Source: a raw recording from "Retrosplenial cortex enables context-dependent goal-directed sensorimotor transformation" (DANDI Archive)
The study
Thirsty head-fixed mice learn to lick for water within 1 s of a 3 ms deflection of one whisker, but only while one of two background noises plays (they alternate every 20 trials); licking after a 10 ms tone is always rewarded. The authors ask how context changes the flow of cortical activity from sensation to movement.

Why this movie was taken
It is one of many widefield sessions, in calcium-indicator mice and calcium-insensitive controls; this excerpt was not chosen for its content. It shows the left dorsal cortex through the cleared skull of an awake female with jRGECO1a (inferred; brighter means more population calcium). One dF/F panel, black -2.3% to white +6.2%, each pixel's 25th percentile subtracted; anterior right, lateral up, midline at the bottom. Pink noise (whisker not rewarded). Whisker deflections at 2.9 and 28.8 s; no-stimulus trials at 12.5 and 20.4 s; no lick response in any. Approximate atlas positions (x from left, y from top, %): whisker S1 (36,42), whisker S2 (34,26), whisker M1/M2 (70,81), retrosplenial (43,90). Frames are 0.15 s apart (15 raw frames averaged), 0-29.85 s; pixels 27.8 µm. Single cells are unresolved; blood volume and movement also alter brightness, uncorrected here; the top right corner is outside the brain.

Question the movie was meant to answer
Where and when, if at all, does cortical fluorescence change around whisker deflections and no-stimulus trials in the unrewarded context?

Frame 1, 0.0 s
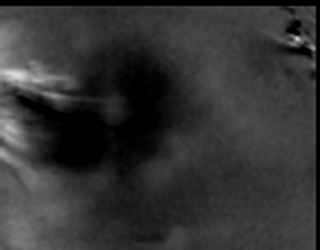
The dorsal cortex of this awake mouse is a sheet of linked areas, and jRGECO1a, the inferred indicator, reports calcium entering many neurons and their processes as they fire, pooled within each pixel. From other work, a whisker deflection drives trigeminal afferents, then the brainstem and thalamus, and reaches contralateral whisker S1 within about ten milliseconds. S1 excites S2 and whisker motor cortex, and frontal areas can help turn that signal into licking. Here pink noise means that a deflection earns nothing, so the experiment probes how far sensory activity travels when it should not trigger action. The no-stimulus trials show what the cortex does unprompted.

No deflection has arrived yet, but the cortex is not uniform. Tissue just anterior to whisker S1, and a second zone posterior and medial to it, lies well below its own low reference level, while a small paler spot remains near S1 itself. Frontal and midline cortex sits near baseline. The somatosensory and neighbouring posterior networks are therefore probably in a quiet phase of spontaneous activity, although increased blood volume could also dim them. Paired bright and dark streaks at the posterior edge follow vessel-like lines, so they more likely reflect vessel or brain movement than firing.

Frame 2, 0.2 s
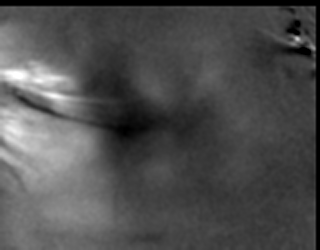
Posterior cortex jumps out of a trough without any whisker deflection. The zone posterior and medial to whisker S1, probably visual and neighbouring parietal cortex, rises from the bottom of the scale to about 3% above its low reference within one 0.15 s step, and the rise extends medially toward retrosplenial cortex. Many local neurons probably fired together, through recurrent and thalamocortical excitation, and let calcium in. One frame cannot say whether this starts a lasting active phase or is a brief burst.

The tissue anterior to S1 also recovers, but only partway to its reference, and a trough persists at and just medial to S1, where the small paler spot no longer stands out. Neighbouring networks are therefore leaving the quiet phase unequally, while frontal cortex barely changes.

So fast a reversal weakens the earlier blood-volume explanation, because vessels usually dilate and constrict over about a second; in a calcium-insensitive control mouse from this study, steps at the same site stayed below 2%. The posterior vessel streaks do change in this step, so movement could add to the rise near them, but the broad rise extends well beyond them.

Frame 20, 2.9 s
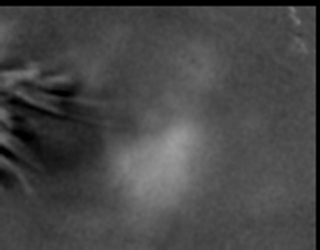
Somatosensory cortex becomes active around the deflection, but the strongest calcium rise is not centred on whisker S1. It lies anterior and medial to it, probably in limb and trunk S1, where it is already about 2% above reference, while whisker S1, S2 and whisker motor cortex stay near baseline. The deflection falls inside this 0.15 s averaging window, so a whisker response may be only starting or diluted.

A body movement could explain the pattern. The posterior vessel pattern, largely stable until 2.4 s, abruptly changes together with structure outside the brain, suggesting a shift of the preparation. Limb feedback or movement-related input may therefore be driving the patch, although spontaneous activity or the shift itself could contribute. That limb S1 is ahead of whisker S1 here also argues against the whisker volley as its source.

Beforehand, cortex fluctuated unprompted: a focal patch anterior to S1 rose at 1.5 s beside deep troughs, then, after a lull, activity spread across S1 and its neighbours by 2.4 s. Posterior cortex rose and fell several times, so its jump at 0.2 s was one of a series of brief bursts.

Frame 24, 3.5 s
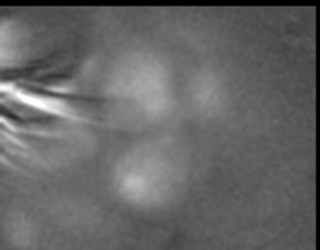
The deflection is followed at once by a broad cortical surge, in which a whisker response is probably mixed with a larger body-related one. At 3.0 s whisker S1 and S2 each rise by nearly 2% in one step, with a small spot at the S1 site and a band beside S2. From other work, a deflection excites whisker S1 and S2 within about 10 ms of each other (PMC6004823), so both could be evoked. However, much of the field rises as far: limb and trunk S1 saturate the scale, and medial frontal cortex, including whisker M1/M2, climbs about 2% before mostly fading by 3.3 s. The frontal rise could be fast spread from S1 or part of a movement.

The limb and trunk patch then breaks up, leaving by 3.5 s a small focus at its posteromedial end, probably trunk S1 or adjoining parietal cortex. A second population, just anterior to whisker S1 and S2, is faint at 3.1 s and grows through 3.5 s, joined by a smaller one farther anterior, probably face S1. This is too slow for the first volley alone; whisking or facial feedback may drive it, or delayed recurrent activity.

The posterior vessel streaks reverse and strengthen at the peak, supporting a body movement, and brain shift may exaggerate the brief surge.

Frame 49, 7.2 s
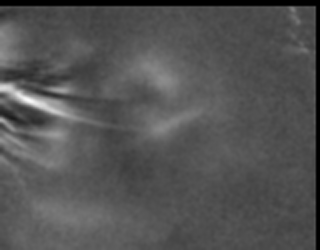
Somatosensory cortex winds down from the surge, then re-ignites without a deflection, using some of the same populations. The probable trunk S1 focus nearly vanishes by 4.1 s, while a compact patch appears at the anteromedial edge of whisker S1. The trunk focus returns faintly at 4.7 s. Tissue just anterior to whisker S1 then builds from 4.8 s into the strongest burst of this interval, reaching about 3.5% at 5.1 s across that tissue and probable face S1, with whisker S1 itself only half as high, and it has gone by 5.4 s.

After a lull, a broad limb and trunk rise follows at 6.6 s. Because both territories fire here without another deflection, their activity around 2.9–3.5 s need not have been whisker-evoked. Local recurrent circuits or repeated small movements could drive them.

Posterior cortex, probably visual or parietal, peaks separately at 6.0 s, and the retrosplenial region dips at 4.7 s and again at 6.8 s before a slight rise at 7.2 s. By then limb and trunk S1 are quiet, leaving a weak arc anterior to whisker S1 and a narrow band medial to it, perhaps along a boundary between body maps, though a vessel could contribute. Whisker motor cortex stays near baseline, so these episodes show no sustained frontal recruitment.

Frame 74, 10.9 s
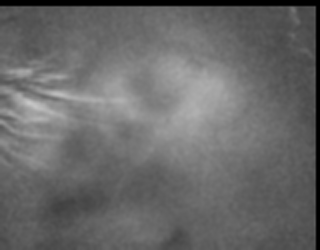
Somatosensory cortex generates repeated bursts and then a wide episode of activity with no stimulus at all, showing how much of its traffic is internal or movement-driven. Probable visual and parietal cortex dips at 7.7–7.8 s and rebounds by 8.4 s, as a band medial to whisker S1 rises between troughs. A compact population anterior to whisker S1 fires at 8.7 s, and medial frontal cortex near whisker M1/M2 brightens faintly just after it, at 8.9–9.0 s, then fades.

Whisker S1 and probable face S1 fire together by 9.5 s, and by 9.8 s firing has concentrated in a strong focus at the anterior edge of whisker S1. After a lull, a ring forms around that site at 10.7 s; by 10.9 s the surrounding territory, probably including face and limb S1, is broadly active while the earlier focus is its relatively quiet centre. Local inhibition or synaptic depression might hold it back as neighbours fire, or different body parts may be moving in turn.

Posterior vessel streaks weaken and partly reverse between 9.0 and 9.8 s, so a small movement could contribute. A posteromedial spot, probably medial visual or posterior retrosplenial cortex, dips as S1 rises at 10.7–10.9 s, arguing against uniform brightening.

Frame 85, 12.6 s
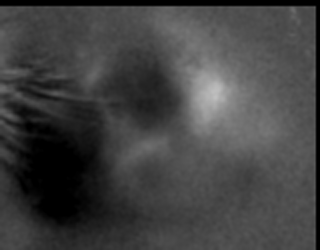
Whisker-related somatosensory cortex produces its strongest surge so far with no deflection, then falls into a deep quiet phase. The population at the anterior edge of whisker S1, the quiet centre of the earlier ring, is close to its reference at 11.4 s and saturates the scale one frame later. The surge covers whisker S1 itself, also near the top of the scale, reaches probable face S1 and carries S2 to half that height; probable visual cortex rises too. By 11.7 s the anterior part is declining while whisker S1 is still above 5%, and by 11.9 s both have collapsed as activity lingers in limb and trunk S1 until 12.0 s. Whisking, self-touch or a recurrent burst could drive this. The vessel pattern keeps its shape through the surge and changes only by 12.0 s, so brain shift is unlikely to have caused it.

By 12.6 s the surged territory and posterior cortex are in troughs, probably from synchronous withdrawal of firing, perhaps through inhibition, though movement may deepen them. A focus farther anterior, probably face or mouth S1, was already active at 12.3 s, so the 12.5 s no-stimulus trial did not start it. Whisker motor cortex rises only modestly during the surge, by about 1%.

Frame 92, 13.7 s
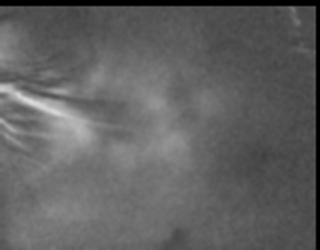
Somatosensory activity moves from a sustained anterior focus to limb and trunk S1, again without a deflection. The anterior focus, probably limb or face S1, holds through 12.9 s while whisker S1 stays depressed, but is gone by 13.2 s. By then a new population, posteromedial to it, is active and briefly extends toward retrosplenial cortex; it peaks around 13.3 s and is breaking up by 13.7 s.

The vessel pattern and structure outside the brain shift abruptly by 13.2 s, so limb feedback from a movement is a likely cause. The pairing resembles the 2.9 s episode and strengthens its movement explanation, although spontaneous recurrent activity remains possible.

Probable visual and parietal cortex mostly recovers by 12.8 s, plunges at 13.2 s, rebounds sharply by 13.3 s and is mildly active by 13.7 s. Network silence may contribute, but brain shift probably exaggerates this plunge. Whisker motor cortex stays near baseline, so the event recruits no clear frontal response.

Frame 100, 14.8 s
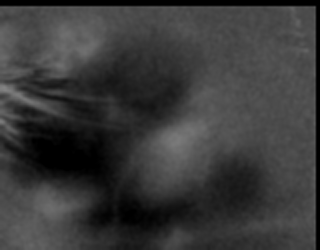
Somatosensory cortex passes from local firing to a broad burst and then a patchy quiet phase, with no stimulus. By 13.8 s two compact populations are active, one anterior to the whisker S1–S2 border and one farther anterior, probably in face or mouth S1. The first surges above 4% at 13.9 s, while whisker S1 itself stays near reference, and fades to a faint spot by 14.4 s; the second weakens as the first peaks, so they are not locked together. Whisking or facial feedback, or local recurrent firing, could drive them.

By 14.7 s much of S1 is active, strongest along an arc in probable limb S1, and the vessel pattern has been changing, again suggesting a body movement. At 14.8 s limb S1 stays active, but visual and parietal cortex, whisker S1 and S2, and retrosplenial cortex are in troughs. Tissue bordering whisker M1/M2 also dips, its clearest fall so far. The vessel streaks and the structure outside the brain barely change in this last step, so brain shift is not an obvious cause. Inhibition or lost recurrent drive could silence these areas together; in Thy1-jRGECO1a mice the signal halves within about 110–180 ms (PMC6181368), so so fast a fall is possible for calcium, although this mouse's line is only inferred.

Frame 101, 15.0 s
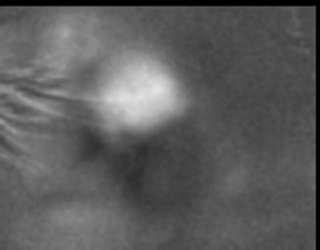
Whisker S1 and the tissue just anterior to it flip from trough to strong synchronous activity within 0.15 s, with no deflection. The active population now covers the whisker S1 site and nears the top of the scale just anterior to it, while S2 is only moderately raised at its edge. jRGECO1a can rise this fast, so the population probably fired together, driven by self-generated whisking or touch, or by a recurrent burst as the quiet phase ended.

Limb and trunk S1 reverse the other way, falling to about their reference or slightly below it just across the medial edge. That opposition argues against a general blood-volume change and may reflect lateral inhibition or a switch in the moving body part. The vessel streaks change little in this step, and shift alone would hardly make this smooth, compact patch.

Visual, retrosplenial and frontal cortex return to near or slightly above reference, so the wide dip at 14.8 s lasted a single frame. Even strong whisker S1 activity here brings whisker motor cortex only back to its usual level, with no clear rise beyond it.

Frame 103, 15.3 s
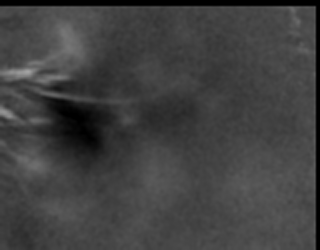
Whisker S1 ends its burst almost at once, and a quiet phase sweeps its surroundings. By 15.2 s the whisker S1 population has fallen to about its low reference, ringed by a trough that is deepest medially and posteromedially. The slightly brighter centre may be calcium still clearing after firing stopped, while synchronous inhibition or lost recurrent drive silences the surround.

The vessel streaks largely keep their pattern through this collapse, so brain shift is unlikely to be its main cause. A fall of more than 4% in one 0.15 s step is quick for jRGECO1a, but the reference is not true silence, so firing that drops below its usual level can pull the signal down steeply.

By 15.3 s the ring has largely filled in and probable trunk S1 is slightly above reference, leaving a weak spot at whisker S1's medial edge. The deepest trough now lies posteriorly, probably in visual or parietal cortex. The streaks have changed by then, so movement may deepen it. Whisker motor cortex stays near baseline.

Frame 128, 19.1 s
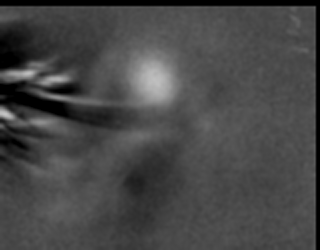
Somatosensory cortex keeps shifting activity between lateral and limb territories with no stimulus. At 15.9 s the population just anterior to whisker S1 and S2 is in a trough while limb S1 fires in an arc around it and visual cortex rebounds. By 16.5 s activity covers whisker S1 and the S1–S2 border and limb S1 is low. A focus forms anterior to whisker S1 at 17.1 s, and limb S1 returns at 17.9 s, though lateral tissue stays mildly active. Anterior whisker S1 fires again at 18.5 s, fades by 18.9 s, and reappears at 19.1 s as a strong, compact focus. Mutual inhibition or alternating facial and limb movements could cause this.

Around 17.0 s medial frontal cortex, including whisker M1/M2, brightens broadly by almost 2%, then fades, so frontal recruitment is possible without a deflection. The vessel pattern and structure outside the brain shift then, and again at 18.0 s, so movement or its optical effect could contribute.

Retrosplenial and medial visual cortex dip briefly at 18.8 s, and at 19.1 s a trough crosses probable trunk S1 or parietal cortex. The vessel streaks have darkened progressively since 18.3 s, making posterior signals less reliable, but the smooth focus is probably neural.

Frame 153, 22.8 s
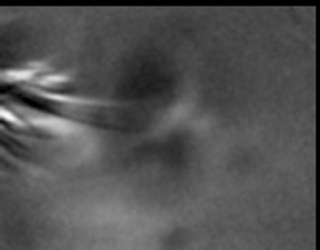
Somatosensory populations fire in strong bursts on either side of the no-stimulus trial, interleaved with deep quiet in orofacial cortex. At 19.4 s the anterior whisker S1 population and a focus in probable tongue and jaw S1 are both near the top of the scale, and at 19.5 s retrosplenial and frontal cortex, including whisker M1/M2, join at 2–3%. The vessel streaks shift just afterwards, so this is probably linked to an orofacial or body movement. It has mostly faded by 19.8 s, and only a small limb focus is present at 20.3 s, before the trial.

Orofacial and limb S1 dip from 20.4 to 20.7 s as visual cortex rises, and at 21.0 s whisker S1, the tissue anterior to it and visual cortex are strongly active, with weaker rises in whisker M1/M2 and retrosplenial cortex. Coming 0.6 s after a trial with no stimulus, this resembles the earlier unprompted bursts.

Tissue anterior to whisker S1 then fires from 22.1 s and exceeds 5% at 22.4 s, bordered by a trough in probable orofacial sensory and motor cortex that deepens at 22.5 s as the burst collapses, and largely recovers by 22.8 s. In trained mice a whisker deflection can transiently suppress orofacial cortex (PMC8285666); here none was given. The streaks keep their pattern, so brain shift alone is unlikely.

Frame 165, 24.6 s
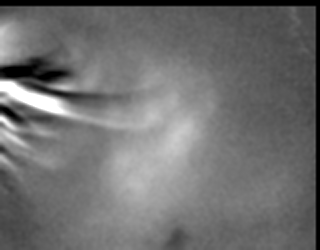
Somatosensory cortex falls quiet, then recruits itself again from its lateral side toward its medial side, with no stimulus. At 23.1 s the trough anterior to whisker S1 and S2 spreads into limb S1, while retrosplenial and medial frontal cortex stay mildly raised. By 23.4 s the medial rise has gone and most of the field is dim, so lost firing may be combined with a blood-volume or arousal change.

By 23.7 s a compact population anterior to the S1–S2 border restarts, perhaps as local recurrent circuits recover or whisking resumes. It grows into limb S1 by 24.3 s, when frontal cortex brightens modestly and a small patch lateral to whisker M1/M2 appears, probably in motor cortex.

At 24.6 s activity has shifted to an arc through probable limb and trunk S1, as the vessel streaks abruptly reverse, suggesting a body movement. The earlier lateral and frontal rise preceded that shift, so it could be preparatory or spontaneous; limb feedback probably contributes to the later arc.

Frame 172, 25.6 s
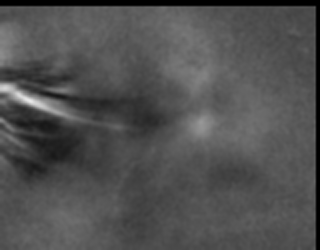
Somatosensory activity hands over from limb and trunk S1 to more lateral populations, then collapses toward a quiet phase, again with no deflection. The limb arc has mostly gone by 24.8 s, leaving a trunk focus. By 24.9 s that focus has faded and patches at whisker S1, toward S2 and farther anterior, probably in face or limb S1, are active together around a quieter centre. Facial feedback following body movement could drive them, or recurrent spread between body maps. The vessel streaks keep their pattern, so brain shift is unlikely to explain the handover.

Firing regroups anterior to whisker S1 at 25.4 s, then shifts anteromedially to a focus that shrinks by 25.6 s. A posteromedial patch, probably medial visual or retrosplenial cortex, peaks separately at 25.5 s. By 25.6 s anterior whisker S1, visual cortex and motor cortex lateral to whisker M1/M2 are in troughs, probably through inhibition or lost recurrent drive. The streaks weaken too, so movement or blood volume may contribute to the wider dimming.

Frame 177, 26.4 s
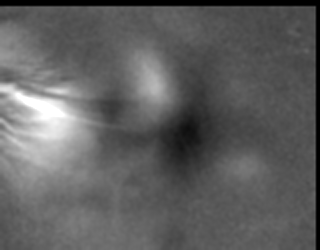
Visual and somatosensory cortex swing between deep quiet and strong firing, sometimes oppositely and sometimes together, with no stimulus. At 25.8 s probable visual cortex, reaching toward retrosplenial cortex, drops below the bottom of the scale, while a population anterior to the whisker S1–S2 border fires strongly. By 25.9 s visual cortex has rebounded to about 2.6% while firing spreads from the lateral population into face and limb S1, so the two are now active together. At 26.1 s the lateral population persists and retrosplenial and medial frontal cortex, including whisker M1/M2, brighten by 2–3%.

By 26.3 s the recently active somatosensory territory is in a trough reaching toward motor cortex while visual cortex stays raised, and a posterior visual focus then saturates at 26.4 s. The anterior S1–S2 population has already restarted while limb S1 stays low; a small patch lateral to whisker M1/M2 rebounds faintly.

Synchronous loss of firing, through inhibition or withdrawn recurrent drive, followed by rebound could explain this. The vessel streaks keep their pattern through both troughs and blood volume changes more slowly, so neither is a likely main cause, though a small shift may exaggerate the final posterior rise.

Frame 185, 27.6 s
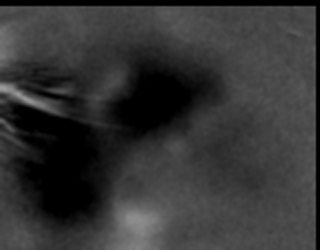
Somatosensory cortex enters one of its deepest, most prolonged quiet phases so far, and visual cortex then collapses much faster, with no stimulus. The lateral population fades by 26.6 s; by 26.9 s a trough forms just anterior to whisker S1, then deepens and widens through 27.4 s to below the scale, while whisker S1 itself stays near reference until 27.3 s. This gradual fall fits calcium clearing after firing stops, through inhibition or lost recurrent drive, but increased blood volume after the preceding bursts could add to it.

At 27.6 s the trough spreads posteromedially and now includes whisker S1, while a small spot near whisker S1 and S2 is spared. Probable visual cortex, which held a small focus at 27.2 s, plunges within about 0.15 s, too fast for blood volume. The vessel streaks broadly keep their pattern, so a small movement may only exaggerate it. A retrosplenial focus is rising at the same time, ruling out uniform dimming. Motor cortex lateral to whisker M1/M2 dips mildly from 27.0 s.

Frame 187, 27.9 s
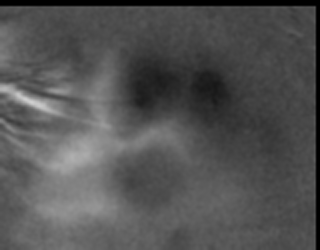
Visual cortex restarts almost at once, while somatosensory cortex leaves its longer quiet phase piecemeal. Probable visual cortex climbs from below the scale to clearly above its reference by 27.8 s, first most strongly in a medial focus, and by 27.9 s a more lateral, probably visual or parietal, population is stronger. Restored thalamocortical or recurrent drive could explain this. So brief a trough again argues against blood volume; the main vessel streak barely changes, though a small movement may have exaggerated the dip.

The retrosplenial focus is gone by 27.8 s, again opposite in phase to visual cortex. The S1 trough shallows from its edges and splits into two lobes, one anterior to whisker S1 and S2 and one probably in face or limb S1. A narrow band along its medial edge joins the visual rise, perhaps as active neighbours re-excite it. Whisker S1 has returned to its reference or just above, with a weak rise at its posterior edge. Whisker M1/M2 shows at most a weak rise.

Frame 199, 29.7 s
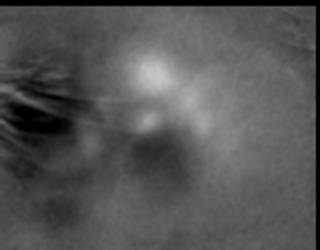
Whisker S1 and S2 rise together in the first frame after the second deflection, the clearest candidate in this clip for a whisker-evoked response. Face or limb S1 fired at 28.5 s, before the stimulus, but most of cortex was close to reference at 28.8 s. At 28.9 s compact foci appear at the whisker S1 and S2 sites, each climbing more than 2% in one step, and in another session of this mouse a rewarded deflection lit the same two sites at the same delay. From other work, whisker S1 responds first, then S2 and whisker motor cortex (PMC8285666). Here medial frontal cortex, including whisker M1/M2, rises about 1.5% in the same frame and has faded by 29.3 s, so any spread forward is brief.

Other areas brighten then too, and structure outside the brain shifts abruptly, so a movement accompanies the response; the vessel streaks barely change.

Tissue just anterior to whisker S1 and S2 then takes over, strongest at 29.3–29.4 s, and by 29.7 s splits into a lateral focus, a small medial one and an arc along limb S1, beside a trough in limb or trunk S1. As after the first deflection, this may be delayed recurrent firing or whisking feedback. Visual cortex has deep local troughs by 29.7 s, possibly exaggerated by movement.

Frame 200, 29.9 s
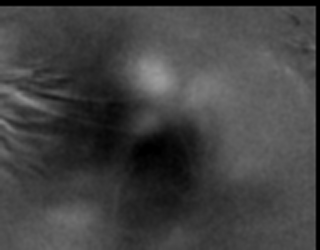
Somatosensory cortex falls into a quiet phase about 1 s after the deflection, with the activity beside whisker S1 dying away rather than spreading forward. The focus anterior to whisker S1 and S2 weakens, the small medial one nearly vanishes and the limb S1 arc shrinks to a faint anterior patch. The limb and trunk S1 trough deepens to the bottom of the scale, and another now includes the whisker S1 site and tissue posterior and medial to it. Inhibition or lost recurrent drive could silence these populations.

The deepest posterior visual trough eases as the vessel streaks brighten, so movement probably exaggerated it, while dimming spreads more widely around it. Movement may also deepen the new troughs, but posterior retrosplenial cortex flips to a mild rise, ruling out uniform dimming. Whisker M1/M2 dips slightly.

Both deflections were followed within one frame by a joint rise in whisker S1 and S2 and a brief frontal one. Only three unprompted moments, at 11.6, 15.0 and 21.0 s, showed a joint S1–S2 step as large, so an evoked response is likely, most clearly at 28.9 s. Neither was followed by sustained whisker M1/M2 activity. With two trials, and movement at both, the size of that response stays uncertain.

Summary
The dorsal cortex works as linked sensory and motor maps, whose pooled firing jRGECO1a reports as calcium. It was rarely still. Probable visual cortex jumped out of a trough at 0.2 s unprompted. Limb and trunk S1 surged at 2.9–3.0 s, around the first deflection, with a smaller rise in whisker S1, S2 and frontal cortex, followed by a population anterior to whisker S1 and S2 at 3.1–3.5 s.

Bursts as strong then came without deflections: anterior to whisker S1 at 5.1 s, a ring at 10.9 s, a saturating surge across whisker S1 at 11.6 s, a flip into and out of whisker S1 activity at 14.8–15.3 s, and orofacial S1 with frontal and retrosplenial cortex at 19.4–19.5 s. Deep troughs followed several bursts (12.6, 22.5, 26.9–27.6 s). After the second deflection, whisker S1 and S2 lit up at 28.9 s, then tissue anterior to them until it faded at 29.9 s. Recurrent excitation, inhibition and movement feedback probably shaped these swings; shifting vessel streaks show that movement contaminated some.

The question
The movie answers this partly. In the first frame after each deflection, whisker S1 and S2 rose together by about 2% (3.0 and 28.9 s), and medial frontal cortex, including whisker M1/M2, by 1.5–2% for about 0.3 s. At 28.9 s the rise formed compact foci on the S1 and S2 sites; at 3.0 s it was hardly more than the rise of the whole field and was outshone by limb and trunk S1. Tissue anterior to whisker S1 and S2 followed (3.1–3.5 and 29.1–29.7 s). Neither no-stimulus trial had such a first-frame rise: cortex fell into troughs at 12.6 s, and an S1 and visual burst came only 0.6 s after the second, at 21.0 s. An evoked S1–S2 response is therefore likely, without sustained motor-cortex activity. But unprompted bursts (11.6, 15.0 s) were larger and movement accompanied both deflections. Two trials, 0.15 s averaging and no rewarded-context comparison in this clip leave its size and any context effect unresolved.

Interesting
1. Medial frontal cortex rose with whisker S1 and S2 after both deflections although no lick followed. A brief sensory volley may reach frontal cortex even when it should not trigger action, or a small movement may have driven both. Confidence is moderate for the rise, low for its cause. Test: average many unrewarded trials at full frame rate, with face and body video regressed out, against rewarded trials.

2. The population active at 9.8 s was the quiet centre of a ring at 10.9 s, then saturated at 11.6 s. Synaptic depression or local inhibition followed by recovery could explain this. It was one sequence, so my confidence is low. Test: two-photon imaging of excitatory and inhibitory cells there, with blood-volume correction.

3. Lateral and limb S1 sometimes fired in opposite phase (15.0, 15.9 s), and orofacial cortex fell quiet beside an active whisker territory (20.9, 22.1–22.4 s). This could mean competition between body maps, as when a deflection suppresses orofacial cortex in trained mice (PMC8285666), or alternating movements. Across the clip lateral and limb S1 rose together more often than not, so confidence in a general rule is low. Test: film face and paws, regress out movement, then silence one territory optogenetically.

